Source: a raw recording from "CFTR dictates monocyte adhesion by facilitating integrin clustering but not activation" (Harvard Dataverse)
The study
The authors ask how the chloride channel CFTR, mutated in cystic fibrosis, affects monocyte adhesion and the integrins behind it. Monocytes were filmed in a flow chamber on three days, with or without the chemokine CCL2 and with 0, 10 or 50 µM CFTR inhibitor.

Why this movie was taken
It is one of many fields recorded so that conditions could be compared; it was not chosen for what it shows. Here CCL2 is present and cells were treated with 50 µM inhibitor (compound and timing not recorded). The paper describes a chamber coated with P-selectin and ICAM-1. Cell source and shear stress are not recorded. Nothing is labelled: greyscale is transmitted light with DIC-like relief, so integrins cannot be seen. Dark bands at top and bottom appear to be channel walls. Flow is right to left (inferred). Single panel, 512 x 512 px, about 0.97 µm per pixel (inferred); 30 raw frames 0.1 s apart (inferred), 0 to 2.9 s, fixed contrast, no registration. No addition during the movie is recorded; time since flow began is unknown. 'Adherence' names the assay, not each cell's behaviour. Cell density varies between fields, and so short a clip cannot show long-term attachment.

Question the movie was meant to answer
Under flow, with CCL2 and 50 µM CFTR inhibitor, which monocytes stay in place, which move, and how?

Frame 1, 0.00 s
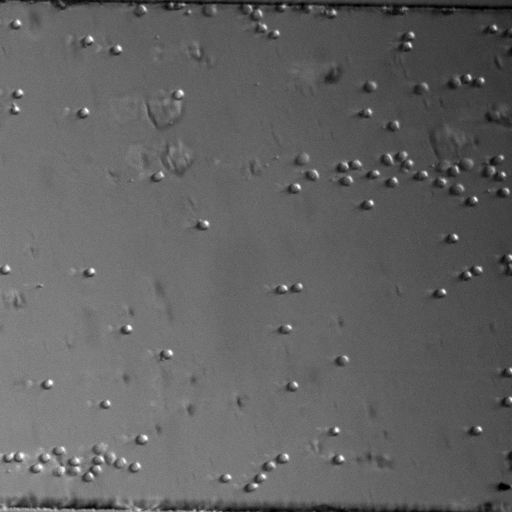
Monocytes here are being tested on the steps by which they leave the blood. The chamber stands in for an inflamed vessel wall: P-selectin normally captures passing cells through PSGL-1, whose bonds form and break fast enough to let a cell roll. CCL2, acting through CCR2, then triggers inside-out signalling (Rap1, talin, kindlin) that extends and clusters β2 integrins such as LFA-1, and these grip ICAM-1 and arrest the cell. In other work, monocytes lacking CFTR clustered their integrins poorly although activation was normal, and adhered less (PMC13685610). The inhibitor asks whether blocking the channel likewise leaves cells rolling or slipping instead of holding.

At this moment dozens of monocytes lie at or near the coated floor, mostly as round, compact bodies with sharp relief. None shows an obvious broad lamella, so they look unspread, which fits either rolling or recent arrest. Many are solitary, but others gather in a band across the upper half, a crowd by the lower wall and a short chain. Such groups could reflect uneven coating, local flow, or attached cells catching newcomers, as leukocytes do through L-selectin and PSGL-1. A single frame cannot separate held cells from moving ones, nor reveal integrin state; displacement under flow must do that.

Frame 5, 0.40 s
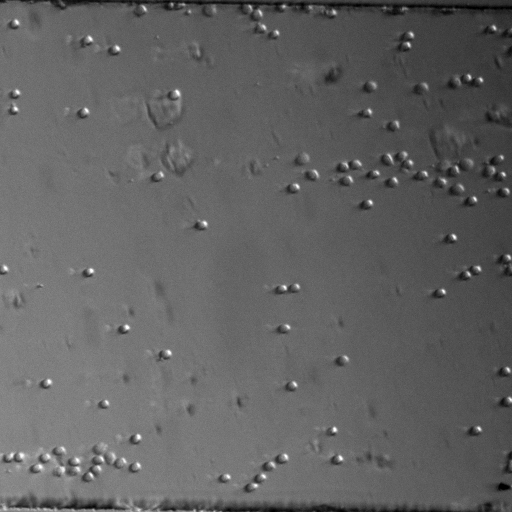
Flow now sorts the monocytes into held cells and creeping ones. The cells crowded in the upper band and by the lower wall mostly keep their places, as does most of the short chain, so something there resists the drag. Many solitary cells slip downstream, in the expected flow direction, while fixed marks on the chamber stay put, which rules out stage drift.

Speeds differ between cells. The monocyte just upstream of the lower crowd covers about 6 µm, roughly half its diameter (about 15 µm/s), while several others move only 1 to 3 µm. Such slow, unequal travel suggests cells repeatedly braked by short-lived bonds, probably P-selectin with PSGL-1, without enough ICAM-1-bound integrin to stop them. Poor integrin clustering under the inhibitor, as described in monocytes lacking CFTR (PMC13685610), would fit, but so would patchy coating or ordinary rolling before arrest. Round cells do not reveal whether they rotate or slide, and 0.4 s cannot establish firm arrest.

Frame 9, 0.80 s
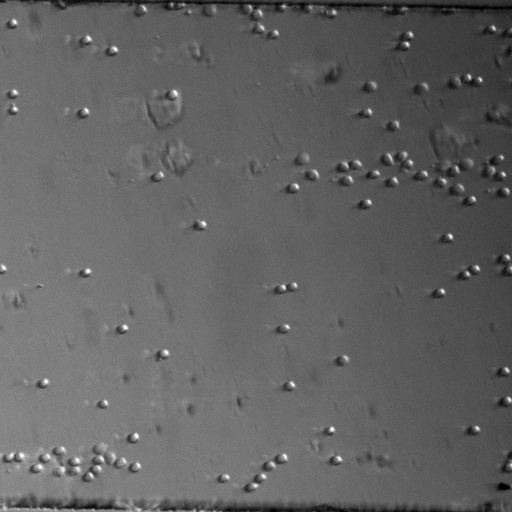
The drifting monocytes are still being braked rather than carried freely, and their speeds vary even within one cell. The cell just upstream of the lower crowd, the fastest before, now advances only about 2 to 3 µm, so it has slowed to roughly 6 µm/s, well under half its earlier pace. Several other solitary cells also cover about 3 µm, one of them taking about 2 µm of that in the last tenth of a second, while some barely shift. A steady flow should not slow one cell while another speeds up, so the likely cause is a changing set of bonds: probably P-selectin tethers loading and breaking, perhaps with brief integrin grips on ICAM-1.

Local adhesion matters too: a lone monocyte in the lower half keeps its place while others near it slip, so holding does not require a crowd. The central band and the lower crowd remain in place. Some held cells show softer relief, perhaps because they are flatter and have more contact with the floor, though a focus difference could look the same. Slowing is not yet arrest, and without an untreated field this cannot be credited to CFTR inhibition.

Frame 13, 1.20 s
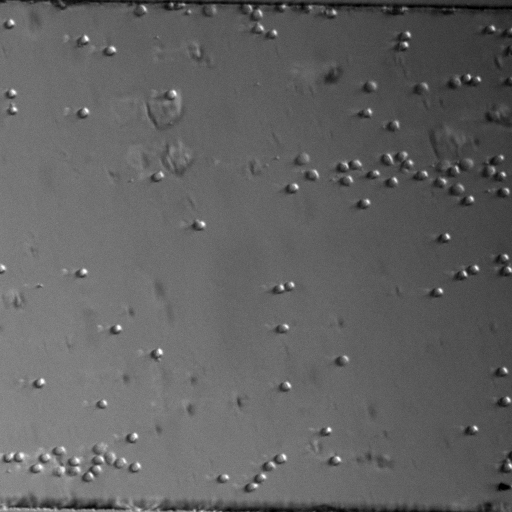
The drifting monocytes move in surges and slowdowns, each braked on its own schedule, as expected when a few bonds bear the load. One solitary cell in the lower half gathers speed over four successive tenths of a second, from about 0.4 to 3.3 µm per tenth, 6 µm in all, as if its tethers were failing one after another. Its neighbour does the reverse, starting at about 2 µm per tenth and slowing to 0.4, about 5 µm in all. Opposite timing in nearby cells argues against a flow pulse and points to local bond rupture and capture, probably P-selectin with PSGL-1. The cell just upstream of the lower crowd continues its slowdown, now moving about 1 µm, close to a stop but not proven arrest.

The cell that slowed carries a small lump at its edge that shifts only about 1 µm over the floor while the body travels about 5 µm past it, so the lump passes from the leading edge to beside the middle of the cell. This could be a surface projection at a rolling contact or an anchored tether, or merely debris on the floor, so rotation remains unproven. The central band, lower crowd and lone holder stay anchored.

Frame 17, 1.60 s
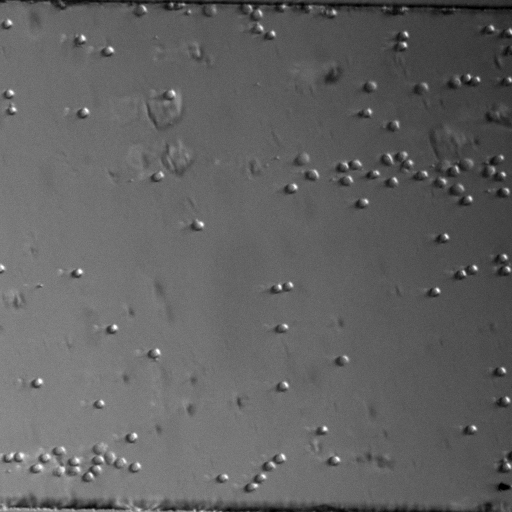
The adhesive brake now acts on each monocyte separately, even between neighbours. In the close pair at mid-field, the downstream cell advances about 2 µm while its partner moves about 1.5 µm, so the gap widens only slightly. The cell just below this pair shifts barely 0.3 µm in the same time. All three should feel much the same flow, so unequal bonding to the floor is the likelier cause.

Elsewhere, one lower-half cell glides on for about 3 to 4 µm as its surge fades, and a cell farther downstream covers about 4 µm at an uneven but sustained 0.8 to 1.4 µm per tenth of a second, without a real pause. Both patterns fit transient tethers, probably P-selectin with PSGL-1, carried in different numbers or renewed at different rates.

The cell just upstream of the lower crowd now creeps only about 0.5 µm, so its slowdown is nearly complete but is not proven arrest. The central band, lower crowd and lone holder remain fixed. The lump-bearing cell moves again, about 2 to 2.5 µm, and its lump now travels with the body, keeping the same place beside it. The lump is therefore no longer fixed to the floor, and nothing here shows the cell turning.

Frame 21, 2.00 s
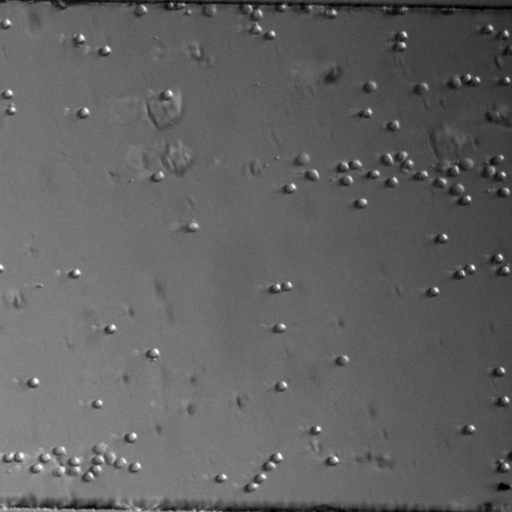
The monocytes keep testing and losing their grip, and one now shows what a release looks like. The solitary cell between the central band and the close pair creeps about 2 µm over 0.3 s, then lurches about 4 µm downstream in the last tenth of a second. It also shifts about 1 µm sideways, and for this one frame its relief fades and a small bump on its edge blurs. Sudden loss of a load-bearing tether, probably P-selectin with PSGL-1, could let the body swing or roll, though rapid movement during the exposure or a change in height would also blur it.

Elsewhere a cell near the lower wall runs about 6 µm, half of it in one tenth of a second, then slows to about 0.5 µm per tenth, as if recaptured. The chain's upstream cell slips 2 to 3 µm toward neighbours that stay put, so chain members are held unequally. The close pair now creeps with little change in its gap.

The lump-bearing cell still carries its lump after moving, making the earlier alternative of floor debris less likely, though debris caught on the cell would do the same. The central band, the lower crowd and the lone holder still resist flow.

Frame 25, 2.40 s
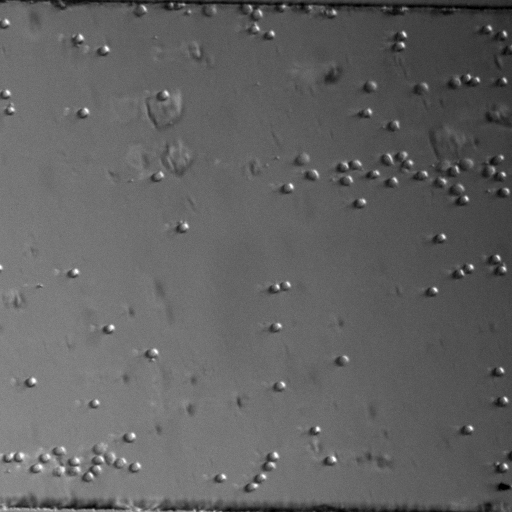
The released monocyte is caught again, completing a slip-and-recapture cycle. The solitary cell between the central band and the close pair travels about 6 µm more in the first tenth of a second, nearly 10 µm with its earlier lurch. It then slows to about 2 µm and finally 1 µm or less per tenth, so new bonds probably took the load within about 0.2 s. P-selectin with PSGL-1 is likely, but integrins could contribute. Its relief rounds up again and an edge bump becomes distinct once more, so the bump was probably hidden or out of focus, not lost. That fits tilting or rotation without proving rolling.

The cell below the close pair glides about 3 to 4 µm, whereas the lump-bearing cell nearly pauses. The chain's upstream cell slips a further 3 to 4 µm and now abuts a stationary neighbour. The central band, lower crowd and lone holder still resist drag, so recapture here remains braking, not demonstrated arrest.

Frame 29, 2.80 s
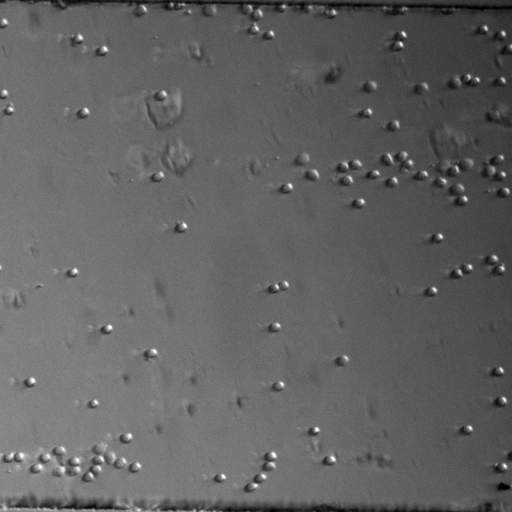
The near-stopped monocyte just upstream of the lower crowd has lost some of its grip again. It slips about 3 to 4 µm, more than half of that in the first tenth of a second, then slows until it barely moves. Its earlier slowdown was therefore not lasting arrest; probably a load-bearing tether failed and the remaining or new bonds, P-selectin with PSGL-1 or weakly holding integrins, took the load. A cell near the upper wall at the upstream edge makes a similar slip, about 4 µm, after creeping until now.

Most other drifters are in a slow phase: the released cell, the cell below the close pair and the lump-bearing cell each creep only about 1 to 2 µm. The lump moves ahead of its own cell, about 3 µm against 1.3 µm, back toward the leading edge. That is the opposite of its earlier lag, so it does not fit simple steady rolling. In the close pair, the downstream cell edges forward about 0.7 µm and its partner about 1.2 µm, so the gap narrows slightly. The chain's upstream cell slides 1 to 2 µm along its neighbour without displacing it, so that neighbour is firmly held.

The central band, lower crowd and lone holder have stayed put throughout. This field thus contains both held and intermittently slipping monocytes, but it cannot assign either state to CFTR inhibition.

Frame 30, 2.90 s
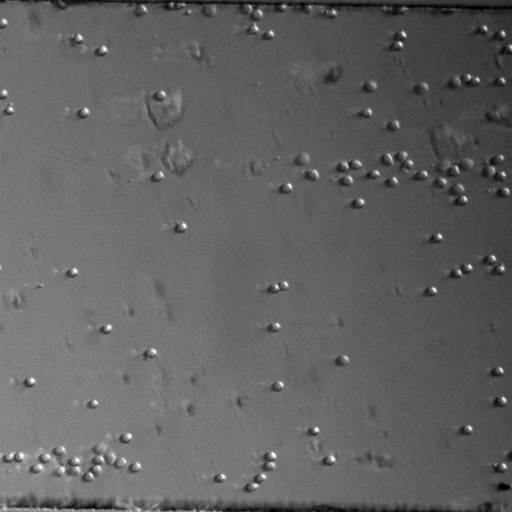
The monocytes stay under adhesive control in this last tenth of a second, and little else changes. Most drifters creep 1 µm or less, close to the limit of what can be measured in so short a step. The clearest mover, the upper cell of a small group near the upstream edge of the field, slips roughly 1.5 µm while the cell just below it stays put. Neighbours in similar flow are therefore still braked unequally, probably by different numbers of P-selectin and PSGL-1 bonds or weak integrin grips. No drifter makes a large lurch here.

The central band, lower crowd and lone holder keep their places to the end, so firm resistance to drag is possible with CCL2 and the inhibitor present, at least over 2.9 s. The slipping cells could be failing to strengthen their integrin bonds, or simply not have arrested yet. Separating these, and testing CFTR's role, needs longer tracking and matched uninhibited fields.

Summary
In this model vessel wall, P-selectin probably captures monocytes through short-lived PSGL-1 bonds, and CCL2 should make integrins hold ICAM-1. Two populations coexist from 0 to 2.9 s. About half the cells that can be followed, mainly in the central band and lower crowd plus the lone holder, keep their places against drag. The rest slip about 4 to 23 µm downstream, typically about 10 µm (roughly 1 to 8 µm/s).

The slipping is uneven and differs between neighbours. The cell just upstream of the lower crowd travels about 8 µm by 0.8 s, creeps until about 2.4 s, then slips again by 2.8 s. The cell between the central band and the close pair lurches at 2.0 s, moves about 10 µm in two tenths of a second, and is braked within about 0.2 s more. The drifters' speeds are essentially uncorrelated, which a flow pulse would not give, so local bond rupture and recapture is the likelier cause. Neither integrin state nor CFTR activity is visible.

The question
The movie answers the descriptive question partly. Comparing 0.00 with 2.90 s, the central band's core, the lower crowd, the lone holder and several other cells, including some above the band, stay in place. Most solitary cells, the close pair and the chain's upstream member move downstream. They creep, slow and lurch, most clearly at 0.8–1.2, 1.8, 2.0–2.4 and 2.8 s. Whether they roll or slide is unresolved. Field 7 of the same condition shows the same chamber spot with most of the band and the lone holder in the same places and the drifters replaced, so holding outlasts this clip, though by how long is unrecorded. In three same-day fields without CCL2, only about 4 to 14% of tracked objects (some of them debris) stay put, against about 20 to 40% in two other fields with CCL2 and inhibitor. This fits CCL2-supported holding but could reflect location. Firm holding is therefore possible with CCL2 and 50 µM inhibitor present, but the movie cannot say whether the inhibitor reduces it. That needs CCL2 fields without inhibitor and longer tracking. If it does, poor integrin clustering rather than failed activation is the better-supported mechanism, from work on CFTR-deficient monocytes (PMC13685610).

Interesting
1. Held and slipping cells are separated in space. Cells along the band's lower edge slip about 9 to 10 µm while its core holds. Patchy ligand or local flow could explain this. The pattern is clear, its cause uncertain. Image P-selectin and ICAM-1 on the floor, and map flow with beads.

2. A few held cells look broader with softer relief, possibly early flattening that enlarges the contact and lowers drag, but most held cells are nearly as sharp as drifters. Confidence is low, because focus could mimic it. Interference reflection microscopy would measure contact area, and activation-reporting antibodies with super-resolution imaging would separate integrin extension from clustering.

3. Held monocytes may obstruct or catch slipping ones. The chain's upstream cell slides about 11 µm, meets a fixed neighbour by 2.4 s, then edges along it. The close pair's spacing also shrinks overall, from about 14 to 11 µm, mostly in the first 1.1 s, despite widening briefly. The contact is fairly clear, but adhesion between cells is a guess. Block L-selectin or PSGL-1 and compare dwell times beside held cells and inert beads.

